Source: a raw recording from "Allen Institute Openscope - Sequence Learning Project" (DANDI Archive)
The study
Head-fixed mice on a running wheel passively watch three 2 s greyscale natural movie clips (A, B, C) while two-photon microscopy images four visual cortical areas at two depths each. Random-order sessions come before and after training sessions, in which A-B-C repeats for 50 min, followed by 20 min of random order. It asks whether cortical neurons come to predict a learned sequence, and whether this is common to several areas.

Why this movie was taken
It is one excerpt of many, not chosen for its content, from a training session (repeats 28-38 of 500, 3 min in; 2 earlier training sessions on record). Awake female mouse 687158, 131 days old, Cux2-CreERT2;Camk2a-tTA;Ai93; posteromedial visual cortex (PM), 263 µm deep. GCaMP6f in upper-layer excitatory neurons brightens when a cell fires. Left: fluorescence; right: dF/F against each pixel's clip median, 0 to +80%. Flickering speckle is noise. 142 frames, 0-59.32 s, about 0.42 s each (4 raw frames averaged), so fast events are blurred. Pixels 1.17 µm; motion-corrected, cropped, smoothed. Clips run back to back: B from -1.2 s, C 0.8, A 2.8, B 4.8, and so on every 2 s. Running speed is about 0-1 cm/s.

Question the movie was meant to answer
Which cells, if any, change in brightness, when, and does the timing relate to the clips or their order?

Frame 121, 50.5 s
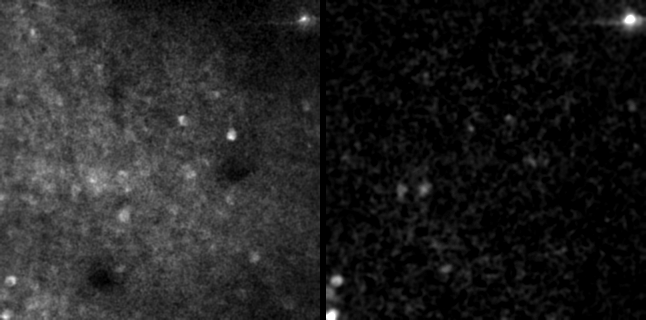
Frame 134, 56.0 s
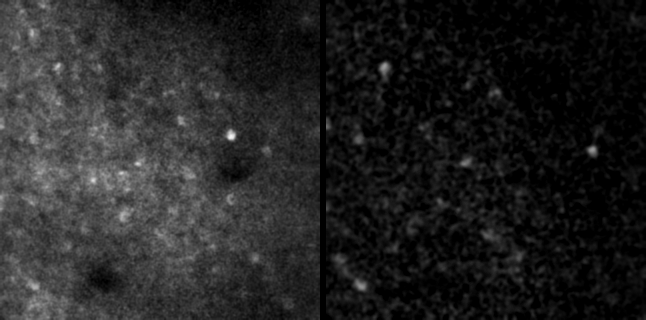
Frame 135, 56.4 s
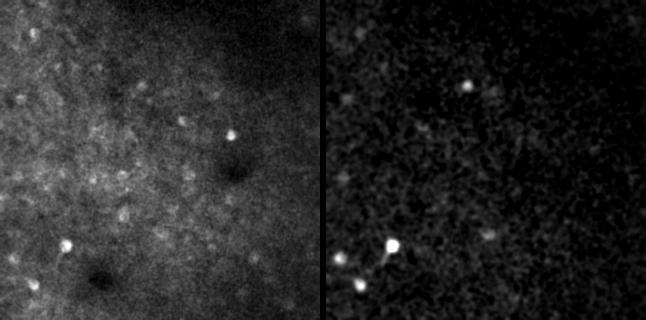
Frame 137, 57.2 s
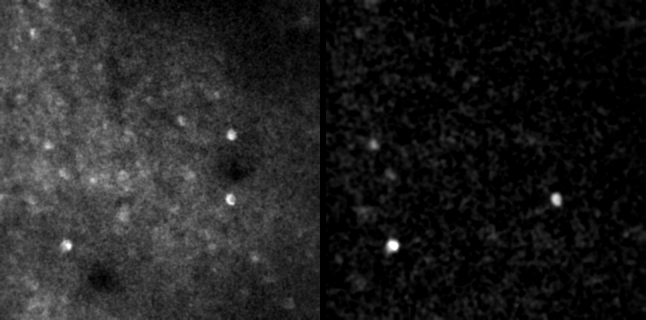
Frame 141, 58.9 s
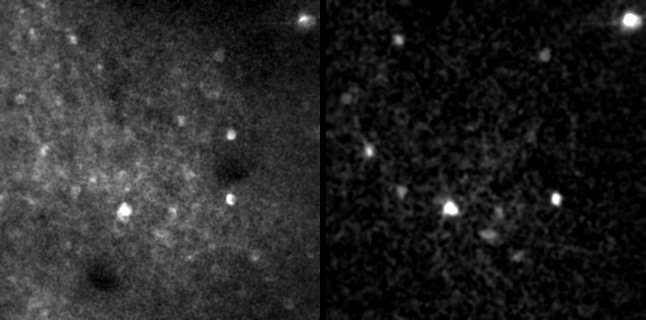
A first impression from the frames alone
Isolated intense flare, silent for about 50 s, then twice within about 9 s. Seen: a source with no comparable earlier event appears at 50.1 s, saturates at 50.5 s with a halo and a streak along the scan line, fades over about 3 s, and returns in place by 58.9-59.3 s. The clip phases differ (mid-to-late C, then late A into B), which argues against one preferred image. The surrounding tissue is dim, so so bright a signal is odd. Established: mesoscopes that image two planes together can leak signal between paired planes. Inference: an unusually strong bursting neuron, an out-of-plane or paired-plane ghost, or an abnormal cell entering a bursting state.

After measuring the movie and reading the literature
Rarely active bright cell, seen on earlier days
A corner spot that stays near its resting level for most of a minute and then flares twice is most likely one unusually bright nerve cell, because flaring spots turn up close to the same place in both other recordings of this mouse, from four and five days earlier.

What could not be tested comes first: the paired plane, raw unclipped counts, a z-stack and full-session traces were not available. A ghost of a real cell in the paired plane therefore remains possible (about 10%), and bursting, focus and cell type are inferred.

What is seen: 1 of 43 detected sources, in the dark upper-right corner, stays near baseline apart from a weak hump at 27-28 s, peaks at 50.5-50.9 s, decays with a time constant near 1.1 s onto a residual, and is rising again when the clip ends. The rises are about +2030 and at least +3180 raw units against noise of 39. The fluorescence panel is not saturated in the first flare.

The deciding evidence is the same mouse on other days. A flaring source lies near the predicted place in 2 of 2 other movies: 3.5 px off on day 126 and 8.6 px off on day 127. Random corner points come that close to a source 0.8% and 5.8% of the time, so the first match is firm and the second probable. On day 126 it flares between 5.5 and about 26 s. This contradicts a cell that newly begins bursting on day 131.

Evidence that went against me: the rest of the field rises modestly with the flares (r = 0.44, no circular shift of 132 as high), though it peaks when the source is low and r is -0.13 on day 126. My top brightness rank was biased by clipping; in the annulus it ranks 2 of 43, 1 of 53 and 5 of 69. The thin row beside it sits at 4-5 px on day 131, 2 px on day 126, and is not detected on day 127. It is not proportional to core brightness, so a neurite is likely but inferred.

Could processing have made it? Affine recurrence in separate recordings and the 0.3 px shifts speak against projection, motion or splicing. Four-frame averaging blurs the rise and could hide a within-bin peak at frame 121, weakening the streak argument. Display clipping flattens peaks and lengthens runs on day 126. Median-based dF/F adds no flare, as the raw panel shows it. The 59 s excerpt creates the impression of a silent-then-active cell: 18 of 43 sources are confined to 12.5 s.

Best explanation: a sparse, bright neuron (about 80%). Five onsets share no clip, too few to exclude tuning. The nearest opened paper, PMC8397750, describes sparse movie-locked episodes in V1; only this one cell's timing is new. Low interest.

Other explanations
1. Paired-plane ghost, about 10%, NOT TESTED (no paired plane). Recurrence across days, the exponential decay and the thin row do not exclude it: a ghost of a real cell would also recur. Only its brightness argues against it (rank 1-5 in the annulus), by inference. Allen pipelines filter ghosts after segmentation (PMC11787536), not in movies like this.
2. Abnormal or calcium-overloaded cell, about 7%. For: slow decay and large signal on day 126. Against: return to baseline on days 126 and 127, faster decay on day 131. 'Entering a bursting state' on day 131 is contradicted by the day 126 activity.
3. Part of a field-wide epileptiform event, under 2%. For: field rises modestly with the flares, r = 0.44. Against: field maximum falls when the source is low; r = -0.13 on day 126; published events are brief, stereotyped and recur above 0.1 Hz. A shared arousal or network state could explain the co-rise; not tested.
4. Motion, focus, detector or splice artefact, about 1%.
5. Clip-locked or learned-order response, low, NOT ADEQUATELY TESTED: 2 onsets on day 131 (about 0.8 s into C; 0.9-1.2 s into A) and 3 on day 126 (A, grey, C). No common clip, but 5 onsets cannot exclude weak tuning; several come roughly a second after a clip change.

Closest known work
Nearest opened: PMC8397750 (passages): V1 cells respond to a repeated natural movie in sparse episodes, stable in time but unstable in gain over weeks. Same: sparse activity under repeated clips across days. Differs: those episodes are movie-locked, in V1, over many cells; here one PM source, no shared clip. Left as new: only this one cell's timing and size.
PMC5289925 (passages): V1 cells tracked 14 days; highly active cells stable. Differs: context tuning.
PMC7459331 (passages): sparse layer 2/3 auditory cells burst to a learned sound. Differs: reliably driven, electrically verified.
PMC5604087 (passages): aberrant events, including 1 of 7 Cux2;Camk2a-tTA;Ai93 mice. Differs: wide network events.
PMC11787536 (passages): crosstalk removal and ghost filtering; bears on rival 1.
PMC10192216 (passages): OpenScope, same mouse line, cells tracked over 3 days; no such flare in the passages read.
PMC9699699 (abstract only): chronic GCaMP toxicity; bears on rival 2.

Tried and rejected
Motion or focus jump (shifts at most 0.3 px). Same-plane twin (best distant r = 0.69; no threshold was fixed beforehand). Scan tail proportional to brightness (row falls while core is level). First onset of bursting on day 131 (active on day 126). Long silence as unusual: 18 of 43 sources here keep above-25%-of-peak activity within 12.5 s. My own 'no field-wide jump'. My own brightness ranking as clean evidence (clipping bias). An earlier phase-correlation registration was replaced by the affine. A check failed on a missing module.

